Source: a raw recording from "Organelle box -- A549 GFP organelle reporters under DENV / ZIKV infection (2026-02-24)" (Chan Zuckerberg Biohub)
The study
Live A549 human lung adenocarcinoma cells, each well carrying one GFP-tagged organelle marker, are imaged in 3D every 6 h, either uninfected (two wells) or after dengue or Zika virus was added. The collection pairs organelle reporters with label-free images across these conditions.

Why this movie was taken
It is one of nine Zika fields with this marker, all from well D3; nobody chose it for what it shows. Left, grey: GFP-tagged VPS35, a marker for retromer / endosomes, as a maximum projection that may not span the cells' whole depth, reduced in size, gamma 0.7; the brightest parts can saturate. Right, grey: label-free phase of the same field, one plane. Scale 0.352 µm per pixel. Only 4 frames, at 0, 6, 12 and 18 h after the first; filming began a few hours after virus was added, exact delay and dose not given. No channel reports which cells are infected, and the machine-predicted nucleus and membrane channels are not shown. Cells can move, divide or detach unseen between frames. Contrast is fixed; bleaching, drift and focus are uncorrected. Fields of one well may overlap and are not independent replicates.

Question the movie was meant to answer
Do the VPS35 signal's distribution and brightness, or the cells' number, shape and appearance in phase, change over 18 h in a Zika-infected well, and how does this compare with uninfected and dengue wells?

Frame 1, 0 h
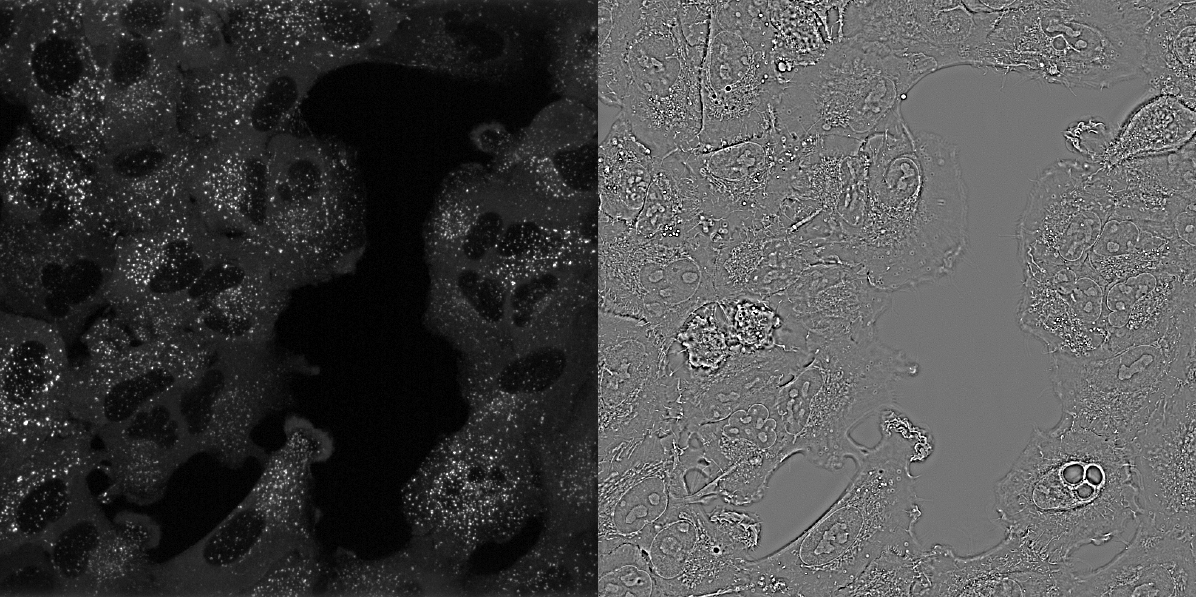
These A549 epithelial cells sort endosomal cargo with retromer, whose VPS35 subunit forms the scaffold with VPS26 and VPS29. Retromer assembles on endosomes, cycling between membrane and cytosol, and known work shows it returning receptors and transporters to the Golgi or plasma membrane, sparing them from lysosomes. GFP-VPS35 shows both pools here: more than two thousand puncta across the field, often densest beside the nucleus, over a fainter cytosolic haze that is largely excluded from nuclei. Cells differ widely in punctum number and brightness, perhaps through expression level or endosome load; one cell bordering the gap is especially dim in both pools.

Zika enters by endocytosis and replicates on remodelled ER, so the experiment asks whether infection redistributes retromer or damages cells. Nothing here identifies infected cells, and virus was added hours ago, so this is not a pre-infection baseline. A couple of nuclei are already cloverleaf-shaped, which A549 cells can show without any virus.

Most cells are flat and well spread, with clear nucleoli, bordering a cell-free gap that takes up about a fifth of the field. One cell extends a broad, curved lamella into it, holding diffuse VPS35 but few puncta, as expected if endosomes stay behind the thin, actin-rich edge. Another contains three large, clear vacuoles, roughly 6-7 µm wide, against its nucleus; VPS35 puncta surround dark voids there. Infection, macropinosome swelling or ordinary stress could explain them. A pair of granular, refractile bodies on the monolayer may be dying cells, or contracted daughters of a recent division.

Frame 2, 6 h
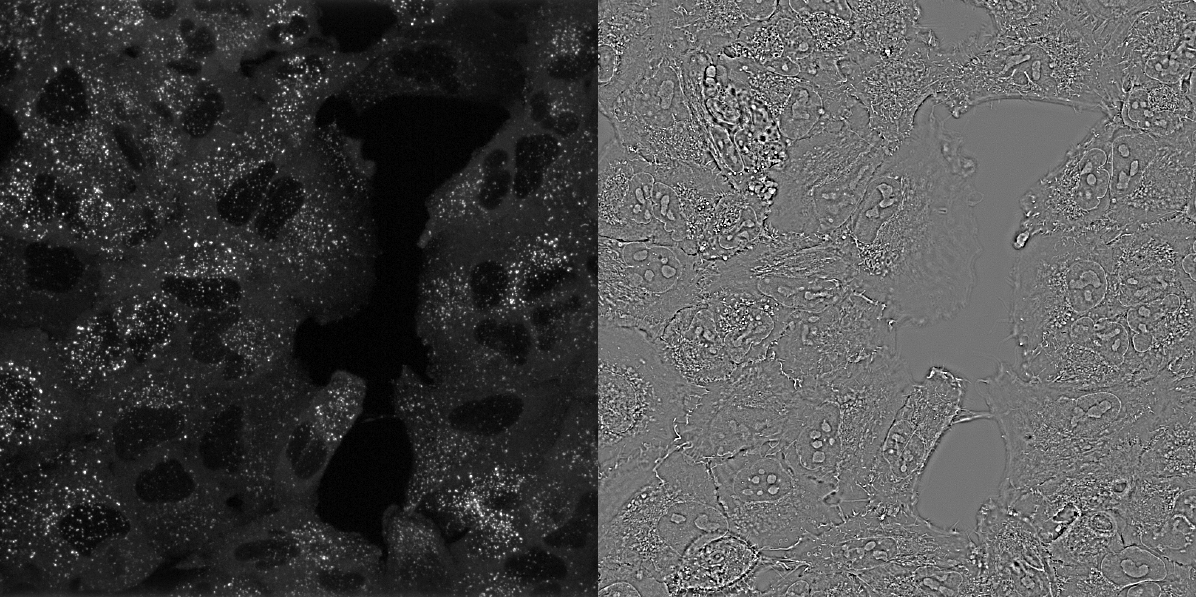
The epithelial cells are closing the gap, mainly by spreading and migrating: cell-free area has fallen by about half. Cells on both sides now face each other across a narrow channel, and the smaller opening near the elongated cell has filled. The large lamella still extends into the gap with wavy, probably ruffling, texture and few VPS35 puncta, so endosomes continue to lag behind the protruding edge. What is probably the same elongated cell is now more compact, with retromer-bearing endosomes clustered between its nucleus and blunt free end; a thin strand links it to the opposite cell, perhaps a retraction fibre or filopodium. A new opening lies along the top border. The field as a whole has shifted little, so it probably opened as cells there moved.

Retromer remains punctate over cytosolic haze, with no field-wide dispersal, clumping or dimming. The three clear vacuoles are no longer recognisable. A cell with similarly dense, bright puncta occupies the same place and holds only less distinct ring-like bodies, so the cell probably survived while its vacuoles shrank or fused. The central refractile pair is gone, by respreading or detachment, while a vesiculated, probably dying cell lies elsewhere. Near the lower border a thick, contracted cell with retraction fibres shows VPS35 haze but no clear nuclear void, so it may be in mitosis. Active spreading argues against widespread damage so far, but does not show whether these cells are infected.

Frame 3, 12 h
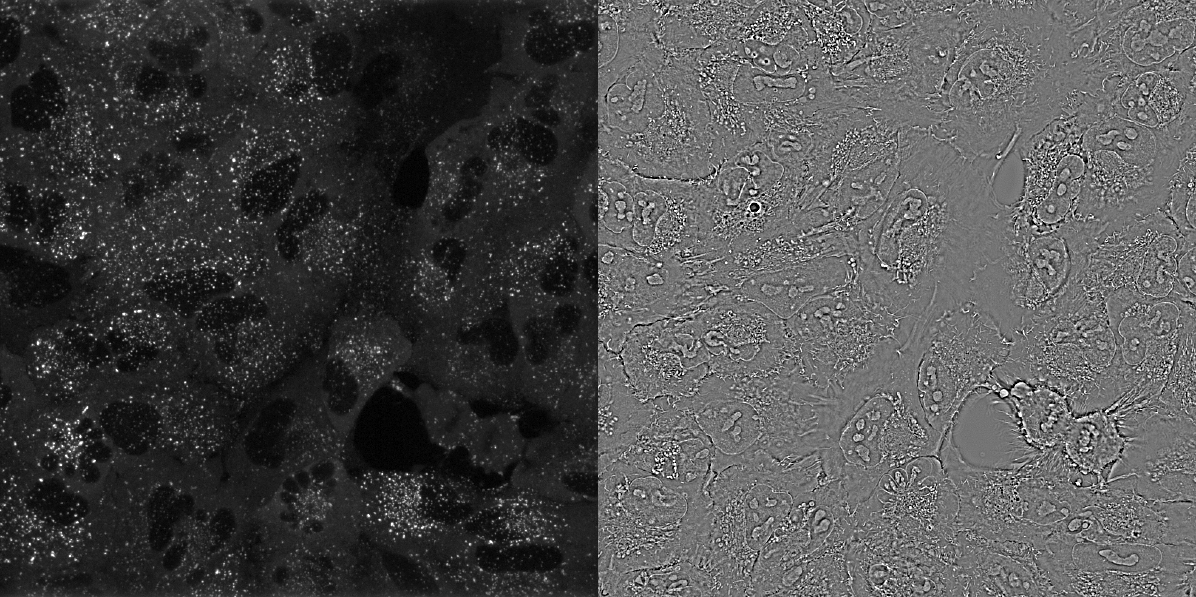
The epithelial cells have nearly sealed the gap: the broad lamella and its neighbours now meet across the channel, leaving two main openings that total about 2% of the field. Smooth, thin cytoplasm with sparse VPS35 puncta covers the former gap, so spreading has again outpaced endosome delivery, although part of the dim zone is the low-expressing cell seen earlier. The elongated cell has broadened, keeping its retromer cluster beside the nucleus.

Beside the larger opening, two small, contracted cells lie together, fringed by retraction fibres. Their few, dim VPS35 puncta, poorly excluded nuclei and coarse central clumps, probably chromatin, suggest daughters just leaving mitosis, when nuclear breakdown would have mixed cytosolic VPS35 through the cell. Division itself was not captured, the parent is uncertain, and stress-induced retraction is possible.

At least two cells now hold a retromer cluster within a ring of dark lobes. In one, phase shows petal-like lobes with nucleolus-like bodies inside, so this is a deeply lobed nucleus rather than a ring of vacuoles. Several other nuclei are notched where they face retromer clusters. Mitotic error or crowding around the centrosome could cause this; in other cells Zika's perinuclear replication compartment bends nuclei into a bean shape (PMC8699624), but nothing here identifies infection. Elsewhere retromer remains punctate, and the vesiculated cell has disappeared, without widespread cell loss.

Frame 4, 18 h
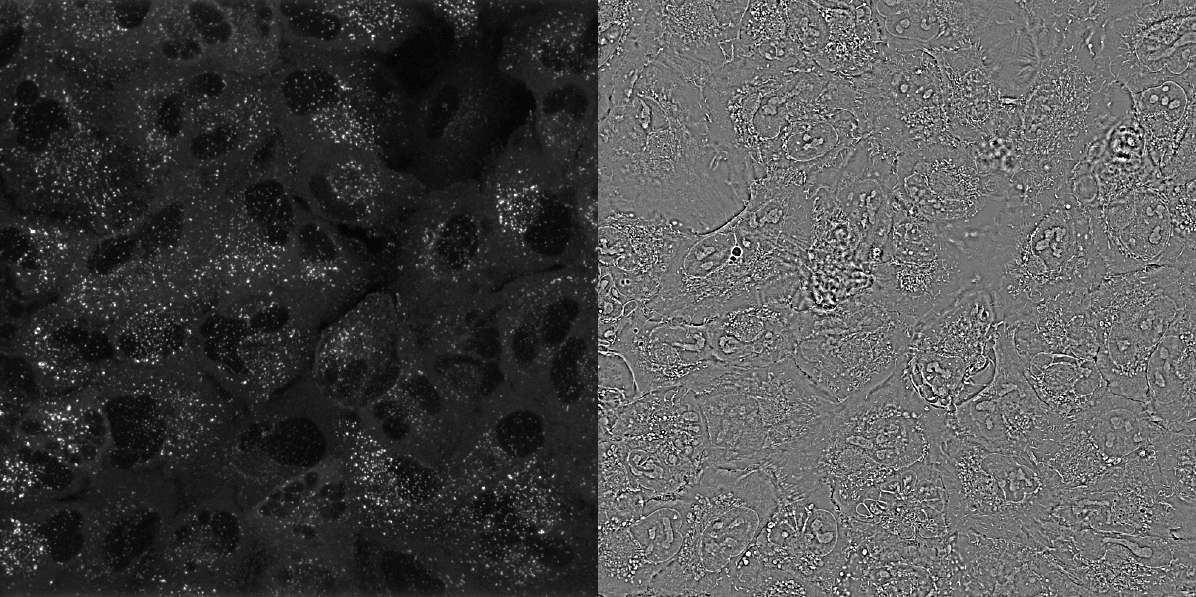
The epithelial cells have closed both remaining openings, with spread cells and thin cytoplasm covering them. One slit remains where VPS35 haze falls nearly to background, but phase shows no free edge there, so it is probably very thin cytoplasm. The two contracted, fringed cells are no longer recognisable. Flat cells with well-excluded nuclei occupy their area, which favours respreading after mitosis, though the cells cannot be matched individually.

Beside the former opening, probably the same elongated cell has become broad and sharply bordered. Clear, crescent-shaped spaces flank its nucleus and VPS35 puncta overlie it, consistent with a thicker cell with vacuoles or folds, or with one cell lying over or inside another. The lobed nucleus below appears to persist around its retromer puncta, so this shape is probably stable rather than a passing stage of division. It is no longer exceptional: by eye, roughly eight nuclei are now deeply lobed or broken into several dark islands around retromer clusters.

New refractile clumps lie on the monolayer, probably dying cells or debris, but most cells remain spread. Near the top, the low-expressing cell again has granular cytoplasm but little VPS35. Retromer stays punctate and often perinuclear; within cells its signal has fallen only about 6% in this interval, a change that bleaching, focus or cell turnover could produce. Retromer itself shows no collective redistribution; the commoner lobed nuclei are the one change worth testing for a link to Zika.

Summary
Retromer, scaffolded by VPS35, assembles on endosomes and, as other work shows, returns selected cargo to the Golgi or plasma membrane. Throughout the movie GFP-VPS35 marked two pools: discrete endosomal puncta, often densest near nuclei, and a cytosolic haze largely excluded from them.

The main change was in the epithelium. At 0 h the cells bordered a gap covering about 20% of the field, with one cell extending a wide lamella into it. The gap halved by 6 h, fell to about 2% by 12 h and was covered by 18 h. The advancing cytoplasm carried few puncta, so endosomes lagged behind the protruding edge. Spreading and migration explain most of the closure. Division probably added cells: nuclei rose by roughly a third, and a pair of contracted, fringed cells at 12 h looks freshly divided, though no division was followed. Refractile, possibly dying cells or debris came and went, while most cells stayed spread. Deeply lobed nuclei around retromer clusters became commoner, from about two at 0 h to about eight at 18 h by eye.

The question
VPS35 stays punctate and often perinuclear in all four frames, without field-wide dispersal, clumping or large loss. Its mean signal per cell-covered area falls about 7% over 18 h.

Compared fields (two uninfected, two dengue, one other Zika) show the same main behaviour: cells close gaps in every condition, and counts of nuclei rise. An uninfected field dims by a similar 6%, so the dimming is not specific to Zika. The share of signal in puncta slips from 0.29 to 0.26 here, a similar relative fall to the other Zika field and the dengue fields (about 7-10%), against 2-6% in the uninfected fields. Field-to-field differences are larger than this, and each virus has only one well, so it is not evidence of a retromer response. Lobed nuclei look commoner at 18 h in the Zika and dengue fields than in the uninfected ones, but that is an unblinded impression and such nuclei also occur uninfected.

Infected cells are unidentified. Zika damage to A549 monolayers develops over days, later at lower doses (PMC9431523), so the absence of an obvious effect could reflect low infection, early timing or genuinely little retromer response.

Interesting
1. At least two cells at 12 h, and more at 18 h, hold retromer puncta inside a ring of dark lobes. Nucleolus-like bodies inside the lobes of one make a lobed nucleus likely. Zika builds a perinuclear compartment around the centrosome that bends nuclei into a bean shape (PMC8699624), but mitotic error could also fragment nuclei. DNA and lamin staining with Zika NS3 or dsRNA, counted blind against uninfected cells, would separate these.

2. Three large vacuoles with VPS35 puncta around them at 0 h were unrecognisable by 6 h, while a similarly bright cell remained there. Retromer may help remodel swollen endosomes, but the puncta may simply lie nearby, and the cell's identity is probable only. Imaging every few minutes with dextran, Rab5, LAMP1 and ER markers would test their origin and retromer recruitment.

3. The broad lamella holds few puncta at 0 and 6 h, as does cytoplasm covering the former gap at 12 h. I am confident of the pattern, not its cause: thin cytoplasm, slow microtubule-based delivery or, in one dim cell, low expression. Imaging microtubules and endosomes together, normalised to cell thickness and haze, could distinguish them.

